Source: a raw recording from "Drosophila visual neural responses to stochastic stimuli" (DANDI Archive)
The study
The authors image neurons of the motion-detection circuit in the optic lobe of living fruit flies viewing visual stimuli. They alter ion channel expression in single cell types to ask how the timing of inputs to the direction-selective T4 and T5 cells relates to speed tuning.

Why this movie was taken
It is one of many recordings in the collection, not chosen for what it shows, so it may be uneventful. It is a two-photon recording (930 nm) of Tm3 neurons, excitatory medulla inputs to T4, in a female carrying RNAi against the calcium channel cacophony in Tm3. Other flies in the set are unmanipulated controls. The single grey panel shows ArcLight, a voltage indicator that dims slightly on depolarisation; voltage signals may be too small to see. The clip runs 0 to 59.69 s in 195 frames, each averaging 4 raw frames (about 0.31 s), using the stated 13 Hz rate (the series header says 3 Hz, taken as an error). The stimulus during the clip and the scale are not recorded. Frames appear already motion-corrected, which can leave black margins and jumps; horizontal stripes or uniform flicker are probably stray stimulus light. 1 px smoothing, fixed contrast, no bleaching correction; the view may be rotated or mirrored.

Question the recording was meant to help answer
How does Tm3 membrane voltage respond to visual stimuli when cacophony is targeted by RNAi, compared with control flies?

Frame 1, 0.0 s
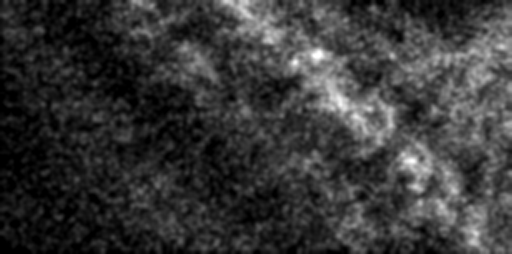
Tm3 neurons repeat through the columns of the medulla and carry brightness-increment signals inward. In other work, L1 releases glutamate that inhibits Tm3. When light rises, L1 hyperpolarises and releases less, so Tm3 depolarises and sends acetylcholine to T4 dendrites in layer M10, where its timing relative to other inputs helps set direction and speed preference. Cacophony is the pore-forming subunit of the fly's Cav2-type calcium channel, best known for triggering transmitter release, but its current could also shape how fast and how far Tm3's graded voltage moves. Knocking it down in Tm3 alone tests that second role, because ArcLight reports membrane potential rather than release.

At this moment Tm3 membrane is concentrated in an oblique band of bright clumps separated by dimmer gaps, as expected where arbors of neighbouring columns line up in one medulla layer. Weaker, diffuse membrane signal flanks the band on one side, and sparse patches on the other are probably arbors in another layer or neurites crossing the plane. Which layer the band represents cannot be settled here. Its brightness mixes indicator amount and membrane density with voltage, so brighter clumps are not necessarily more hyperpolarised cells. One frame gives only a baseline: neither a visual response nor any knockdown effect can be read yet.

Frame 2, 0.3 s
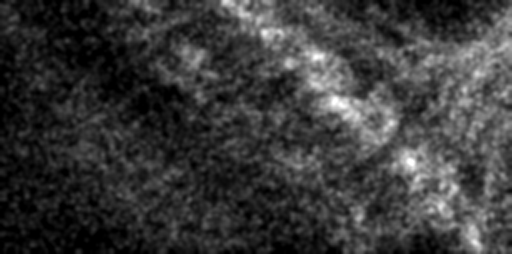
The Tm3 arbors show no voltage change that can be separated from noise over this third of a second. The same clumps, the gap between neighbouring arbors and the loop of membrane around a dim centre all persist, so the plane is still sampling the same arbors. Small bright grains within the clumps rearrange without any coherent dimming along the band, which fits photon noise better than depolarisation, since a shared response should lower ArcLight across a whole arbor.

This does not show that the cells are silent. In other work, Tm3 responds to light increments with transient, graded depolarisations (PMC5342825), and ArcLight changes are usually small. A brief response would be partly averaged away within one frame, and without stimulus timing we cannot know whether one was due. The lack of visible change therefore says nothing about the cacophony knockdown.

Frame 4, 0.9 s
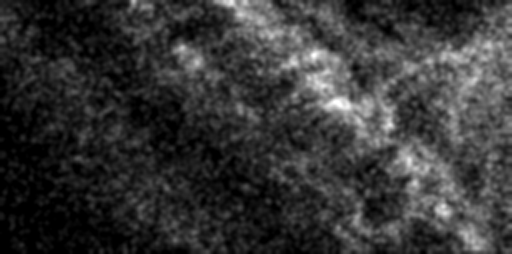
The Tm3 arbors have probably not changed; too few photons reach each frame for their fine outlines to be read one frame at a time. The membrane loop looks closed at 0.6 s and more open at 0.9 s, a dim oval beside it seems more sharply bordered, and a dim pocket across the band gains a faint rim. Redrawing of this size at 0.9 s is expected from photon noise on fixed arbors, so it needs neither movement through depth nor a cell changing shape. The dim areas are probably unlabelled profiles, such as other neurons' processes or tracheae.

The clump just past the gap is about a tenth dimmer than at 0.3 s, which alone could pass for depolarisation. That is only about two and a half times the usual scatter between frames for a patch this small, it rests on one frame, and the band as a whole does not dim with it. A local response is possible, but no voltage change can be claimed.

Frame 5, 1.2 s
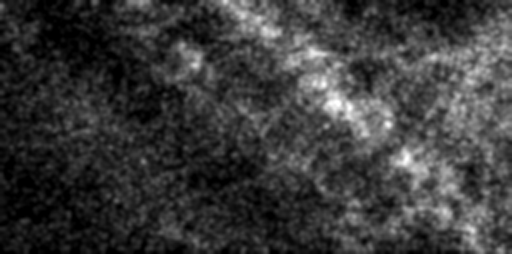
The Tm3 clump just past the gap is back at its usual brightness by 1.2 s, so whatever dimmed it did not last. Its return within 0.3 s is compatible with a brief local depolarisation ending, but a chance low count in one frame would look the same, and nothing marks a stimulus at that moment. The band shows no shared change with it.

The membrane loop now looks filled, the dim oval less bordered and the pocket across the band less rimmed. These changes do not follow one another as they would if the whole plane had shifted and come back, and each is within what photon noise produces over fixed arbors. They say nothing about how deep the unlabelled spaces are. Tm3 voltage therefore remains unresolved.

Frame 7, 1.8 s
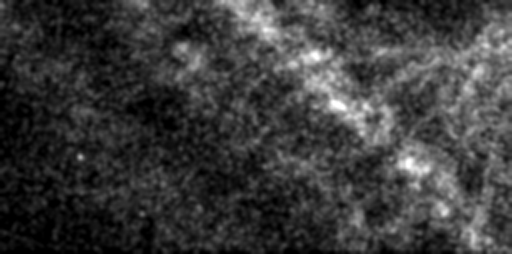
Beside the band, thin Tm3 processes can now be picked out within signal that looked diffuse at 1.2 s. Some border the dim oval, and one runs along a dark gap near the band's far end. They are probably axons or cell-body fibres gathering as they leave or enter the arbor layer, since several lead away from the band toward a common bundle. Tm axons do collect into bundles where they leave the proximal medulla for the lobula (PMC6797552), but the layer here is not known. Their clearer appearance is probably a favourable frame, with photon noise hiding them in others.

The membrane loop, filled at 1.5 s, again shows a dim centre, and the clump past the gap is bright. Neither departs from what noise on a fixed arbor would give, so the brighter clump is not evidence of hyperpolarisation. Tm3 voltage remains unresolved.

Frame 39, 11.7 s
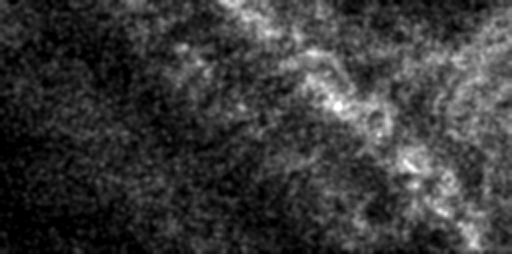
The Tm3 arbors keep the same structure over these ten seconds. When successive frames are averaged, the clumps, the gap, the ring-like loop, the arc beside the upper clump and the strands toward the bundle are all sharply preserved. The loop's sharp, blurred and filled appearances between 9.8 and 11.7 s are therefore mainly photon noise. ArcLight sits in the membrane, so the ring could outline a swollen Tm3 process with dim cytoplasm, or Tm3 membrane around an unlabelled profile.

The tissue also shows a timing cue. Uneven horizontal light across the frames, probably from the stimulus display, fades at about 3 s and resumes near 9 s, as if stimulation paused and restarted. Over the band, Tm3 ArcLight averages slightly brighter in the pause, by about 1.4% compared with the stretch before it. That is the direction expected if the cells were a little less depolarised without stimulation, but one pause is too little to distinguish this from drift. There is no steady bleaching, and the cacophony question stays open.

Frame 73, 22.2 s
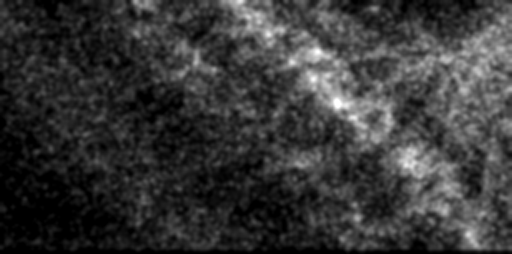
Tm3 ArcLight now dips as the probable stimulus light returns. The uneven light stops at about 14 s and resumes near 19 s, and over the first 1.5 s after that the arbor band averages about 4% dimmer than just before. It stays nearly 2% below the pause through 22 s or so. The dimming is spread along the band and the sparser arbors, while the darkest tissue does not dim with it, so a loss of background light is a poor explanation. It fits a small shared depolarisation during stimulation. However, ArcLight's fluorophore is also pH-sensitive, and a slow drift of fluorescence is not excluded by so few cycles.

The arbors themselves hold their arrangement. The membrane loop surrounds a dim centre, the pocket across the band is rimmed, and the arc beside the upper clump is still there when frames are averaged, so these are lasting anatomy. The effect of cacophony knockdown cannot be judged without the stimulus record and control flies.

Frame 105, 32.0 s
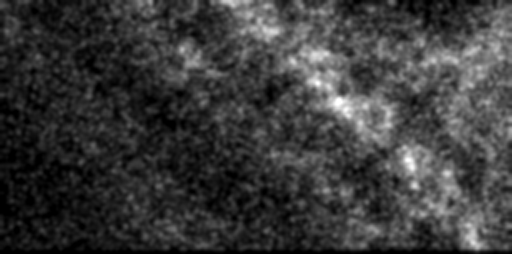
The Tm3 arbors brighten again as the probable stimulus light stops near 24 s, and the band averages nearly 2% brighter through the pause to about 29 s. When the light resumes, the band is only about 0.7% dimmer up to 32.0 s, much less than at the previous onset. Either the response varies from one stimulus to the next, which would be expected if the stimuli differ, or the earlier dip was partly unrelated to vision.

The small Tm3 patch away from the band seems branched at 22.2 s, a short streak from 30.5 to 31.7 s and broader at 32.0 s. Averaged frames show one fixed, elongated patch roughly parallel to the band, so these shapes are photon noise, as are the changing outlines of the loop. A thin strand in the flanking signal is likewise fixed anatomy that single frames catch unevenly.

RNAi normally lowers cacophony long before imaging, so a steady baseline does not argue against knockdown. Its effect would more likely lie in the size or timing of stimulus-locked responses.

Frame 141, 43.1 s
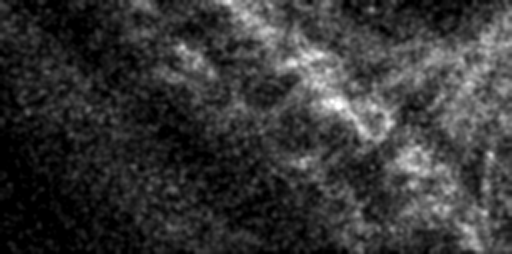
Tm3 ArcLight follows the probable stimulus cycle more clearly here. After the uneven light stops near 35 s the arbor band brightens by about 2.7%, and when it resumes near 39.7 s the band drops by about 5% over the first 1.5 s, then partly recovers. The sparser arbors and the flanking processes dim at the same onset. A shared depolarisation during stimulation would do this, with partial recovery if the response adapts. Non-electrical causes, such as a change in pH or fluorescence drift, remain possible, and single frames are too noisy to show it by eye.

The thin processes seen beside the band at 42.2 s, and partly at 43.1 s, are stable anatomy, as is the strand along the dark gap near the band's far end. On this flank they converge on a bundle, so they are probably axons or cell-body fibres. The stalks joining arbors in different layers are more likely the parallel strands crossing the dim tissue between the band and the sparse patches, which averaged frames reveal. The loop's crisp and blurred appearances remain photon noise. Cacophony's role cannot be separated out in one fly.

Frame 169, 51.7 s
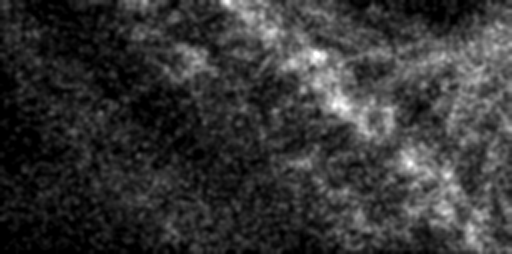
The Tm3 cells repeat the same slow cycle. The band brightens after the probable stimulus light stops near 44.6 s, then averages about 5% dimmer in the first 1.5 s after it resumes near 50 s. The flanking processes and sparser arbors dim as well, and they are still low at 51.7 s. With several cycles now agreeing in direction, a stimulus-linked depolarisation is the likeliest reading, although the dimming could include slower chemical effects on ArcLight.

The clumps, gap and loop keep their places. The knockdown neurons therefore show no sign of swelling, fragmenting or losing membrane during the recording, although subtler developmental effects would need control flies to detect. In other work, Tm3 lacking cacophony also had no visible structural defect (PMC5342825). The blurred loop at 50.8 s and the ring at 51.7 s differ no more than photon noise allows. The dim oval beside the loop, bordered by faint Tm3 membrane, is a persistent unlabelled space.

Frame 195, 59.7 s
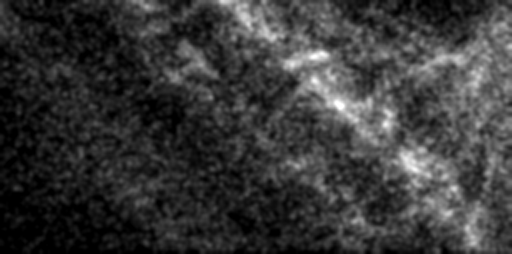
The Tm3 arbors reach the end of the recording with the same structure and recover their brightness once more. After the probable stimulus light stops near 55 s, ArcLight over the band rises by about 3.5% relative to the preceding stimulated stretch, and the flanking processes and sparser arbors rise too. The dimming was therefore reversible and not bleaching, as a return from a small shared depolarisation would be.

The short bar across the band at the upper clump, and the faint thin process below it on the side away from the flanking signal, are fixed anatomy that happens to show well at 59.7 s. The process borders a dim, unlabelled pocket and continues toward the sparse arbors, so it may be a stalk joining two Tm3 layers. The loop's stronger far edge at 59.7 s and the ring-like clump past the gap at 58.5 s are within photon noise.

Testing cacophony's effect would require averaging fixed arbors over known stimulus times and comparing control flies.

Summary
Tm3 neurons repeat across medulla columns and pass brightness increments to T4. In other work, less glutamate from L1 depolarises Tm3, which then releases acetylcholine onto T4; ArcLight should dim slightly as this happens. Here the Tm3 arbors form a band of bright clumps, with sparser arbors on one side and processes converging on a bundle on the other. Averaged frames show this structure, including a ring-like loop, unchanged from start to finish; the loop's apparent opening and closing in single frames is mainly photon noise, not brain movement or a changing cell. What does change is slow and shared. Uneven horizontal light, probably from the stimulus display, comes and goes about every 10 s, roughly 5 s on and 5 s off. Tm3 ArcLight over the band averages about 2% dimmer when it is on, and is lower in each of the six lit stretches than in the pauses next to it. Brightness recovers each time, so this is not bleaching, and the darkest tissue does not follow it. The knockdown neurons stay structurally stable.

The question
The movie gives a hint of a response but does not answer the question. The dimming fits a small depolarisation during stimulation, strongest after the onsets near 19, 40 and 50 s. It is unlikely to be chance (about 1 in 100 against randomised traces), focus did not differ between the two states, and added background light would not dim the arbors. Yet the stimulus times are inferred, six cycles are few, and ArcLight also responds to pH. Two other flies with the same RNAi did not dim in their lit stretches; one brightened by about 4%. In a control fly with an equally clear light cycle no change was found. The sign is thus not consistent between flies, and the dimming cannot be credited to cacophony loss. Responses shorter than a 0.31 s frame could be missed. Known stimulus times, the original frame rate, identified layers and many flies are needed. Layer matters because removing cacophony from Tm3 altered calcium signals in some arbors but not others: smaller in the cell body and lobula arbors, larger in M5, unchanged in M1, M8 and M10 (PMC5342825).

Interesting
1. The shared dimming during probable stimulation is the main finding. It lasts for seconds, whereas Tm3 is known for transient responses, so it may be a summed response to a changing stimulus, a slow depolarisation, or acidification with activity. I am fairly sure of the dimming, not of its cause. A voltage-insensitive membrane marker with similar pH sensitivity would separate these.

2. Tm3 membrane lastingly outlines a dim centre in the loop. This could be a swollen process with unlabelled cytoplasm, or Tm3 around another neuron. A cytosolic marker or electron microscopy would tell, and controls would show whether RNAi matters. In other work, Tm3 lacking cacophony kept normal gross structure (PMC5342825).

3. Parallel thin strands cross between the band and the sparser arbors, including the process below the upper clump, and are probably stalks joining layers. The converging processes on the other flank are more likely axons or cell-body fibres. Voltage could be compared along single cells if sparse labelling and a depth stack identified them.

